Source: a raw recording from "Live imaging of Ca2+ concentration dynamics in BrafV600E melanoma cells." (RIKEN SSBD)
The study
The authors ask what triggers Ca2+ transients in mouse tumour cells, used as a proxy for prostaglandin E2 secretion. They use intravital imaging, cultured cells and whole-mouse reporter imaging.

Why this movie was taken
It is one of a set of whole-mouse recordings of tumour promoter reporters. Anaesthetised mice, three in the upper row and four in the lower, bear subcutaneous BrafV600E melanomas expressing Akaluc luciferase from a Ca2+-responsive NFAT promoter. Ptgs1/Ptgs2 (COX-1/COX-2) double-knockout tumours are on day 4, with parental tumours on the opposite flank (inferred); which side is which is not recorded. The upper row may have had a COX inhibitor (inferred from the file name). AkaLumine was injected intraperitoneally before imaging, delay unknown. Left: reflected light, grey. Right: bioluminescence of the same field, black through red and yellow to white. 20 frames, 70 s apart, 0 to 22.2 min; pixel size unknown; fixed contrast. Cells are not resolved. Light depends on substrate delivery and clearance as well as reporter amount. Isolated specks are camera noise; black notches or streaks right of saturated pixels are artefacts.

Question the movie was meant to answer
How does NFAT reporter light compare between the two flanks and between the two rows of mice, and how does it change during the recording?

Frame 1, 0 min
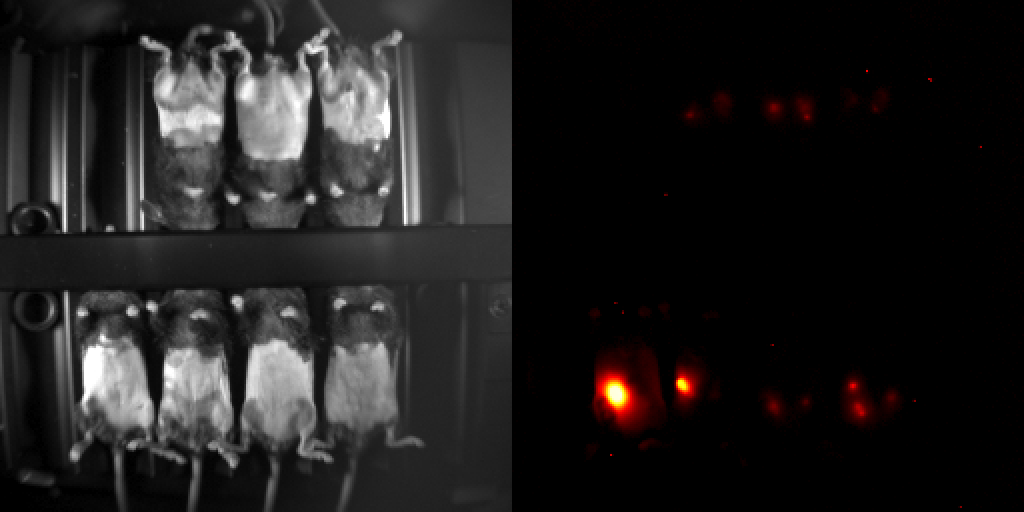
Each mouse carries small melanomas under the shaved skin of both flanks, whose cells report past Ca2+ activity. Cytosolic Ca2+ activates calcineurin, which dephosphorylates NFAT; NFAT enters the nucleus and drives Akaluc, which emits light by oxidising AkaLumine. In cultured cells an NFAT-driven luciferase first rises about 2 h after stimulation [PMC5855827], so the reporter integrates Ca2+ history rather than tracking single transients, and light also scales with viable cell number and substrate supply. Ca2+ can also activate phospholipase A2, freeing arachidonate for COX-1/2 to make prostaglandin E2. COX loss therefore acts downstream of Ca2+, so a flank difference could reflect prostaglandin feedback onto Ca2+, or simply tumour size: BrafV600E tumours lacking both COX enzymes stay smaller than COX-competent ones even before adaptive immunity acts [PMC4597191].

Reporter and substrate are already present, since tumours in both rows emit at the start. In the lower row the same flank dominates in all four mice: intensely in the first, strongly in the second, weakly in the third, and as two foci in the fourth. The first mouse's diffuse body glow is probably light scattered from its tumour, and it hides the opposite flank. Upper-row tumours are dim but not uniform. The second mouse's two tumours are nearly equal, and each about matches the third lower-row mouse's dominant one, while the third mouse's are barely detectable. COX inhibition or later substrate delivery could explain the dimness. Without a genotype key, the brighter flank cannot be called parental.

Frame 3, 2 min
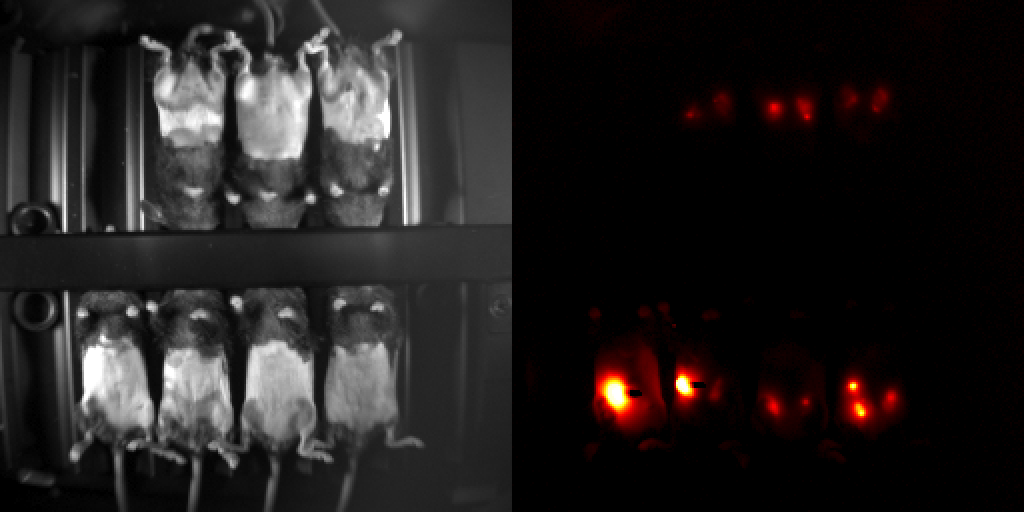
AkaLumine is probably still reaching the melanomas, so the Akaluc they already contain emits more light. Over about two minutes both flanks brighten together in the third and fourth lower-row mice, roughly sevenfold in the third, and the weaker opposite tumour of the second mouse emerges. New NFAT-driven transcription and enzyme synthesis would be too slow for this, and a Ca2+ burst shared by separate animals is unlikely. Absorption from the peritoneum into blood, then diffusion into tumour cells, explains the common rise better.

The upper-row tumours rise on a similar relative scale: about threefold in the first mouse, fivefold in the second and more in the third, which started near the detection limit. They remain dim because they began dim, and the unequal rises suggest that substrate uptake or timing differs between animals. This weakens any early comparison of the rows as a readout of COX inhibition. The two flanks of one mouse share a circulation and make a fairer pair, though local perfusion may differ. The dominant lower-row flank stays dominant, but the first two mice's brightest tumours are saturated, hiding further increase.

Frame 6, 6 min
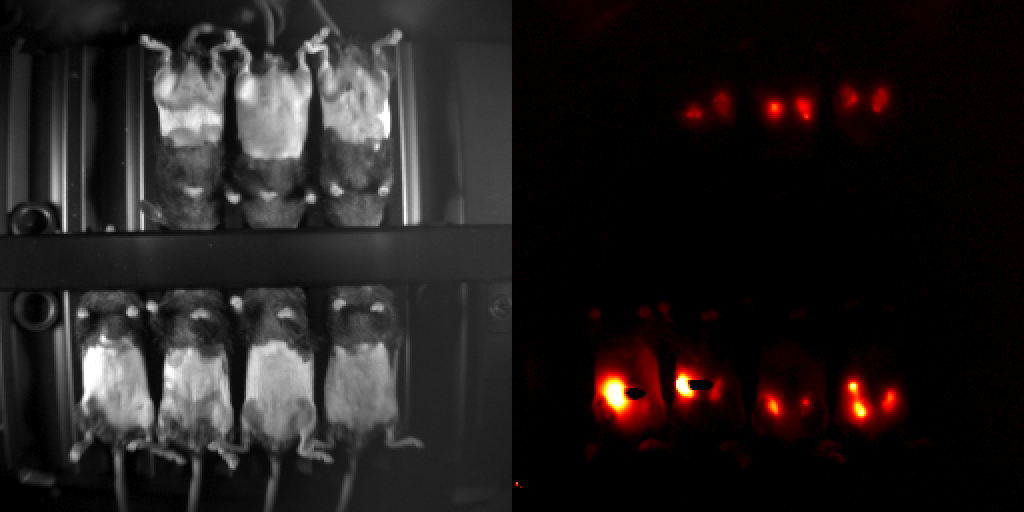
AkaLumine is probably still building up in the melanomas, so their existing Akaluc keeps emitting more light. Between 2 and 6 minutes light about triples in the third lower-row mouse and in the fourth's weaker tumour. The second mouse's weaker tumour also roughly triples. Its dominant tumour is saturated, but the glow around it grows by about half, so its output is probably still climbing too. No tumour gives a flash that would suggest a Ca2+ event.

The upper-row tumours gain just as much in proportion, about 2.6- to 3.3-fold, and both flanks of each mouse take part. Sibling flanks do not rise in strict proportion, however. The third lower-row mouse's dominant tumour pulls further ahead of its partner, whereas the fourth's weaker tumour starts to catch up. One shared blood concentration cannot alone explain that, so substrate probably enters each tumour at its own rate, set by local perfusion and tissue depth. In young subcutaneous tumours given D-luciferin, slow light onset has been attributed to immature vessels [PMC2910476]. Every lower-row mouse keeps its dominant flank, but flank ratios this early are not yet ratios of reporter.

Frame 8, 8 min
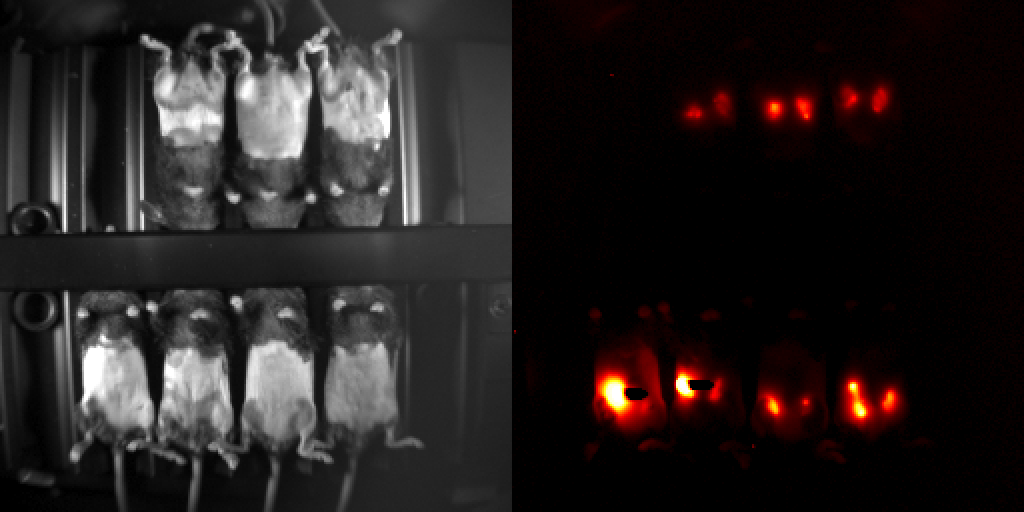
The melanomas are still gaining light, probably because AkaLumine enters the tumour cells faster than it is cleared and consumed. From 6 to 8 minutes the upper-row mice brighten by about 40 to 60%, the third lower-row mouse by about 30%, and the weaker tumours of the second and fourth by about 50%. The third lower-row mouse now climbs more slowly than before, whereas the upper row keeps its earlier pace, so tumours in different animals are at different stages of substrate filling. A faint separate focus also becomes discernible on the first lower-row mouse's masked flank, probably its weaker tumour.

The fourth lower-row mouse's dominant tumour has two foci that seem to be joining. Tumour growth is far too slow to close that gap in minutes. Their cores are at the camera's ceiling while the light between them keeps rising, so they look more joined than they are; light scattered from two nodules, or from one lobed tumour, would fill the gap. Every lower-row mouse keeps its dominant flank. As the upper row is still rising, slow substrate delivery remains a live explanation for its low light, alongside lower reporter content or fewer viable cells.

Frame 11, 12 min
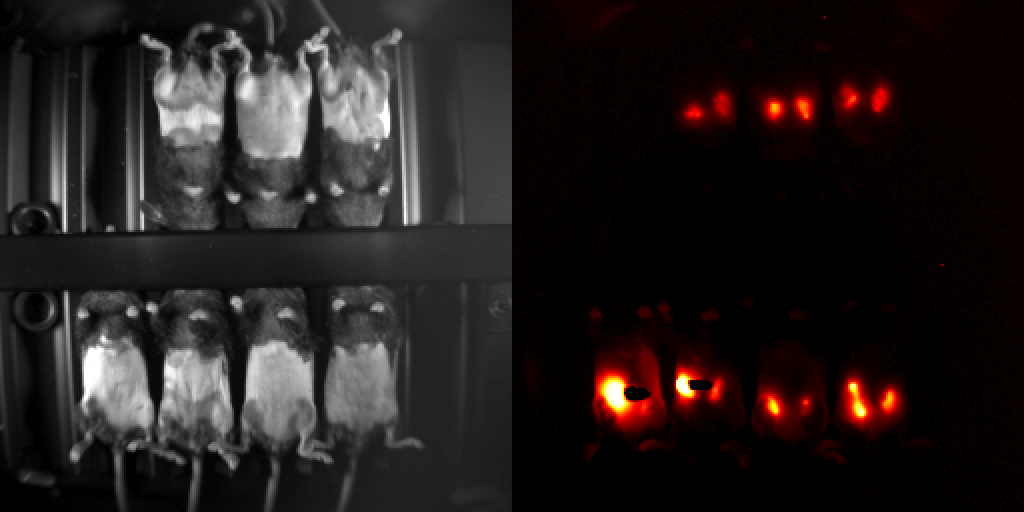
The upper-row melanomas are still gaining light quickly, probably because AkaLumine delivery to their cells outpaces its clearance. Between 8 and 12 minutes the first mouse brightens by about 80%, the third by about 65% and the second by about 40%, with both flanks of each taking part. The rise is too gradual and too widely shared to suggest a Ca2+ event in one tumour, and two flanks on one blood supply would be expected to rise together.

The lower row is more mixed. The third mouse and the fourth's weaker tumour gain about 25%, and the second mouse's weaker tumour about 70%. The second mouse's saturated dominant tumour, judged by the glow around it, has almost stopped rising. Within one animal, then, the bright tumour is near its maximum while its partner still fills, which points to local delivery and loss as well as whole-body supply. The upper row is narrowing its gap to the third lower-row mouse's dominant tumour only slowly, and the flank rankings in the lower row are unchanged.

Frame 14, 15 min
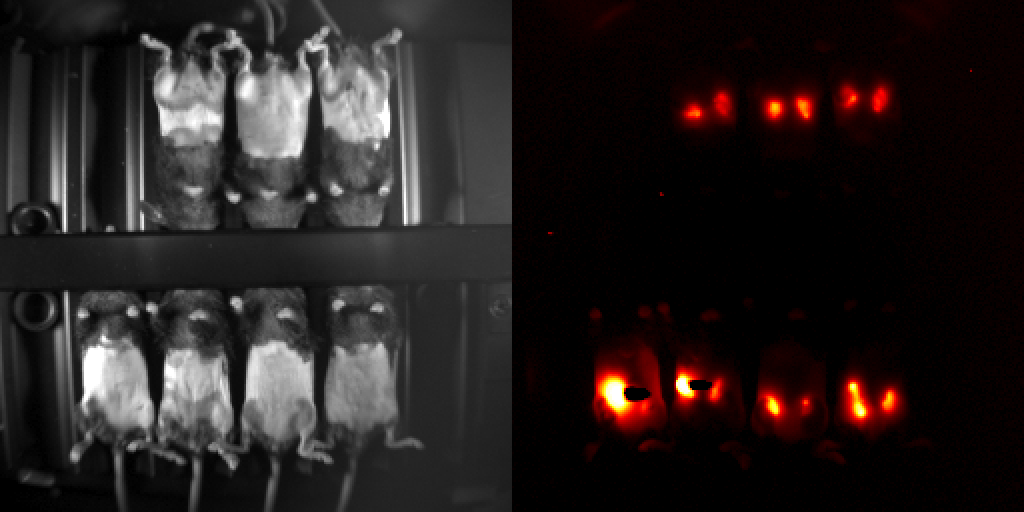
The melanomas no longer move together: some have reached their maximum light while others are still filling with AkaLumine. Between 12 and 15 minutes the third lower-row mouse gains nearly 30%, both tumours in step, and the second's weaker tumour about 17%. The upper row's second mouse peaks at about 14 minutes and then slips slightly, its third gains about 10%, and its first gains about 60%, mostly in one 70-second step on one flank. Such a step is too quick for new Akaluc; local blood flow, oxygen supply or breathing could cause it, but the movie does not report them.

The first local decline appears in the fourth lower-row mouse, where one of the dominant tumour's two foci dims at its core while the rest of the tumour holds. Loss of substrate there probably now exceeds supply. Because each tumour peaks at its own time, no single frame compares all of them at the same stage. Lower reporter content, which COX inhibition could cause, fewer viable cells or slower substrate entry all remain possible for the upper row. Steady light would not mean quiet Ca2+, because this slow reporter would not resolve brief transients.

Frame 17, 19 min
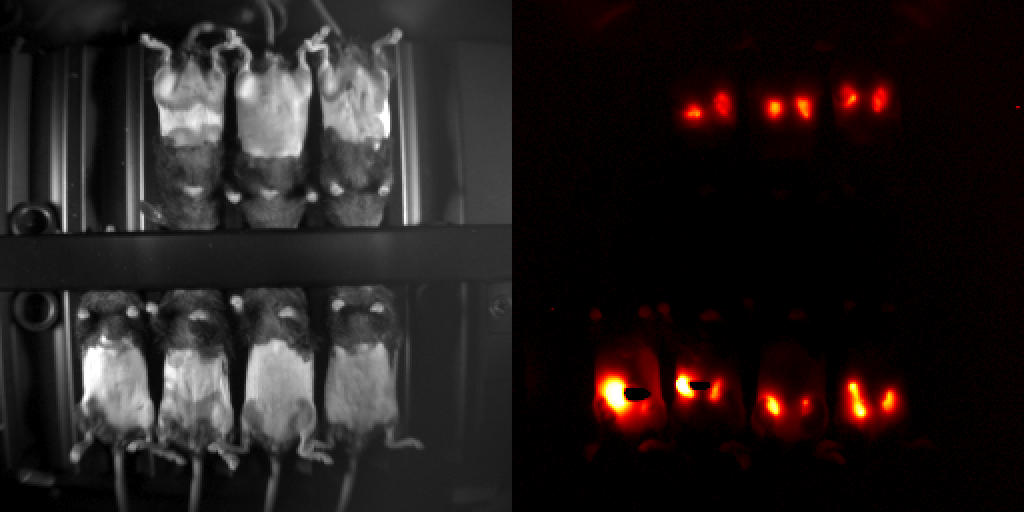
The melanomas continue to diverge, probably because AkaLumine enters and leaves each tumour at its own rate while Akaluc content barely changes. From 15 to 19 minutes the third lower-row mouse brightens by a further 25% or so, both flanks together, and the upper row's first and third mice by about 20% with some flicker. The upper row's second mouse is on a true plateau. In the second lower-row mouse the glow around the saturated dominant tumour shrinks by about a tenth while the weaker tumour on the other flank gains about 30%. A change in blood substrate alone would not move two tumours of one animal in opposite directions.

The flank ratio is therefore informative but not immune to delivery. Poor substrate supply to a whole mouse could explain the upper row's low light, but its near balance would also need similar local delivery on both flanks. A systemic COX inhibitor could produce both if prostaglandin feedback supports NFAT activity, by making parental tumours behave more like the knockouts; the EP1 prostaglandin receptor does raise cell Ca2+ in other systems [PMC7509579]. That remains a guess, because treatment and flank genotype are unconfirmed, and tumours more evenly matched in size would look similar.

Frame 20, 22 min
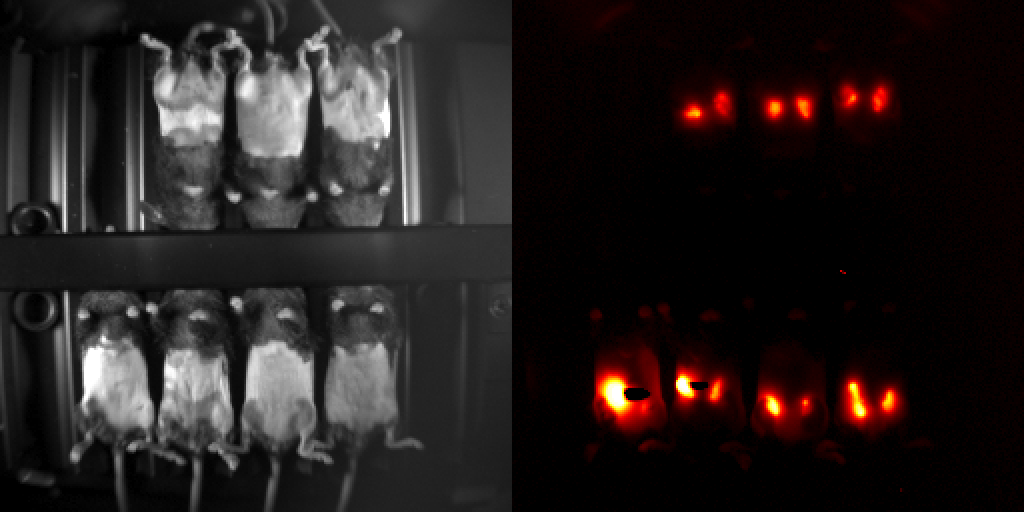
The melanomas end the recording at different stages: some are still gaining light while in others AkaLumine loss has probably overtaken supply. Between 19 and 22 minutes the third lower-row mouse gains another 14% or so and the second's weaker tumour about as much. Meanwhile the glow around the first two mice's saturated tumours, one focus of the fourth's dominant tumour and the upper row's second mouse all fall by several percent. One tumour of the upper row's third mouse drops by about 40% in a single 70-second step and partly recovers, with its partner unaffected. Enzyme turnover could not do that; a brief change in local blood flow, oxygen or breathing might.

Every lower-row mouse keeps the same dominant flank throughout, so the inequality most likely reflects reporter content, viable cell number or perfusion. The rows lie head to head, so the matching anatomical flank is reversed in the upper row, and there it is not consistently brighter; the third mouse favours it only slightly. Upper-row tumours emit about as much as the lower row's weaker flanks. That fits COX inhibition removing a prostaglandin-dependent NFAT difference, but without tumour sizes, genotype sides or confirmed treatment it remains a guess.

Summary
The melanoma cells report their Ca2+ history slowly. Ca2+ activates calcineurin, NFAT enters the nucleus, and Akaluc accumulates over hours and emits light when AkaLumine reaches the cells. At 0 min every mouse already has tumour light, so the reporter was made before imaging. From 0 to 8 min tumours brighten many-fold on both flanks in both rows wherever they can be followed. New transcription would be too slow for this, and Ca2+ bursts shared by separate animals are unlikely, so substrate arrival is the best explanation. There is no common plateau. The third lower-row mouse rises to the end, more than doubling between 8 and 22 min, and the upper row's first mouse roughly quadruples. The upper row's second mouse peaks at about 14 min. In the second lower-row mouse the glow around the saturated tumour shrinks after about 12 min while its weaker partner still gains. Such divergence within one animal suggests that local delivery and loss matter as well as whole-body supply. Every lower-row mouse keeps the same dominant flank, while upper-row flanks stay nearly balanced apart from flicker. Individual Ca2+ transients are beyond this reporter's resolution.

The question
Partly answered. In all four lower-row mice the same flank is brighter at every frame where both can be seen. At 22 min the ratio is about 7 in the third mouse and 2.6 in the fourth, whose ratio was about 12 at the start; it falls as the weaker tumour catches up, so a flank ratio depends on when it is read. Saturation prevents a ratio in the first two. Upper-row flanks are nearly equal, with no consistent winner, and emit about as much as the lower row's weaker flanks. The change over time probably reflects substrate, with a different time course in each tumour. Timing differs between mice in the companion Gnaq-knockout recording too: there the lower row's brighter tumours peak within about 7 min and then fade while some upper-row tumours are still rising. Balance fits COX inhibition removing a prostaglandin-dependent difference, but genotype sides, treatment and tumour sizes are unknown. Size matters, because COX-1/COX-2-null BrafV600E tumours are smaller early through innate immune control [PMC4597191].

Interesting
1. The lower-row dominant flanks vary greatly between mice. The third mouse's equals the best upper-row tumour at 0 min and is about 2.5 times brighter at 22 min. Tumour take, immune control, NFAT activity or substrate entry may differ between hosts. The variation is clear but its cause is not; a constitutive second luciferase and tumour weights would normalise for cell number and delivery.

2. The fourth lower-row mouse's dominant tumour has two foci from 0 min. After about 12 min the core of one dims by nearly a fifth while the light between them still rises. They could be separate nodules, or regions of one tumour that differ in perfusion, viability or Ca2+ history. I am fairly sure of the foci and the dimming, and unsure of the cause. Sections stained for Akaluc, nuclear NFAT and vessels would tell.

3. Ears, paws and the third lower-row mouse's trunk glow faintly. Ears and paws are brightest beside the first mouse's intense tumour and rise and fall with it, and surfaces away from the mice glow too, so scattered tumour light is likely there. The trunk glow levels off by about 9 min although that mouse's own tumours then double, so light from neighbours or from AkaLumine itself may contribute; AkaLumine alone gives a liver signal in mice without luciferase [PMC8803776]. I am moderately sure that it is not tumour spread; substrate-injected tumour-free mice, and masking the tumours, would separate these.

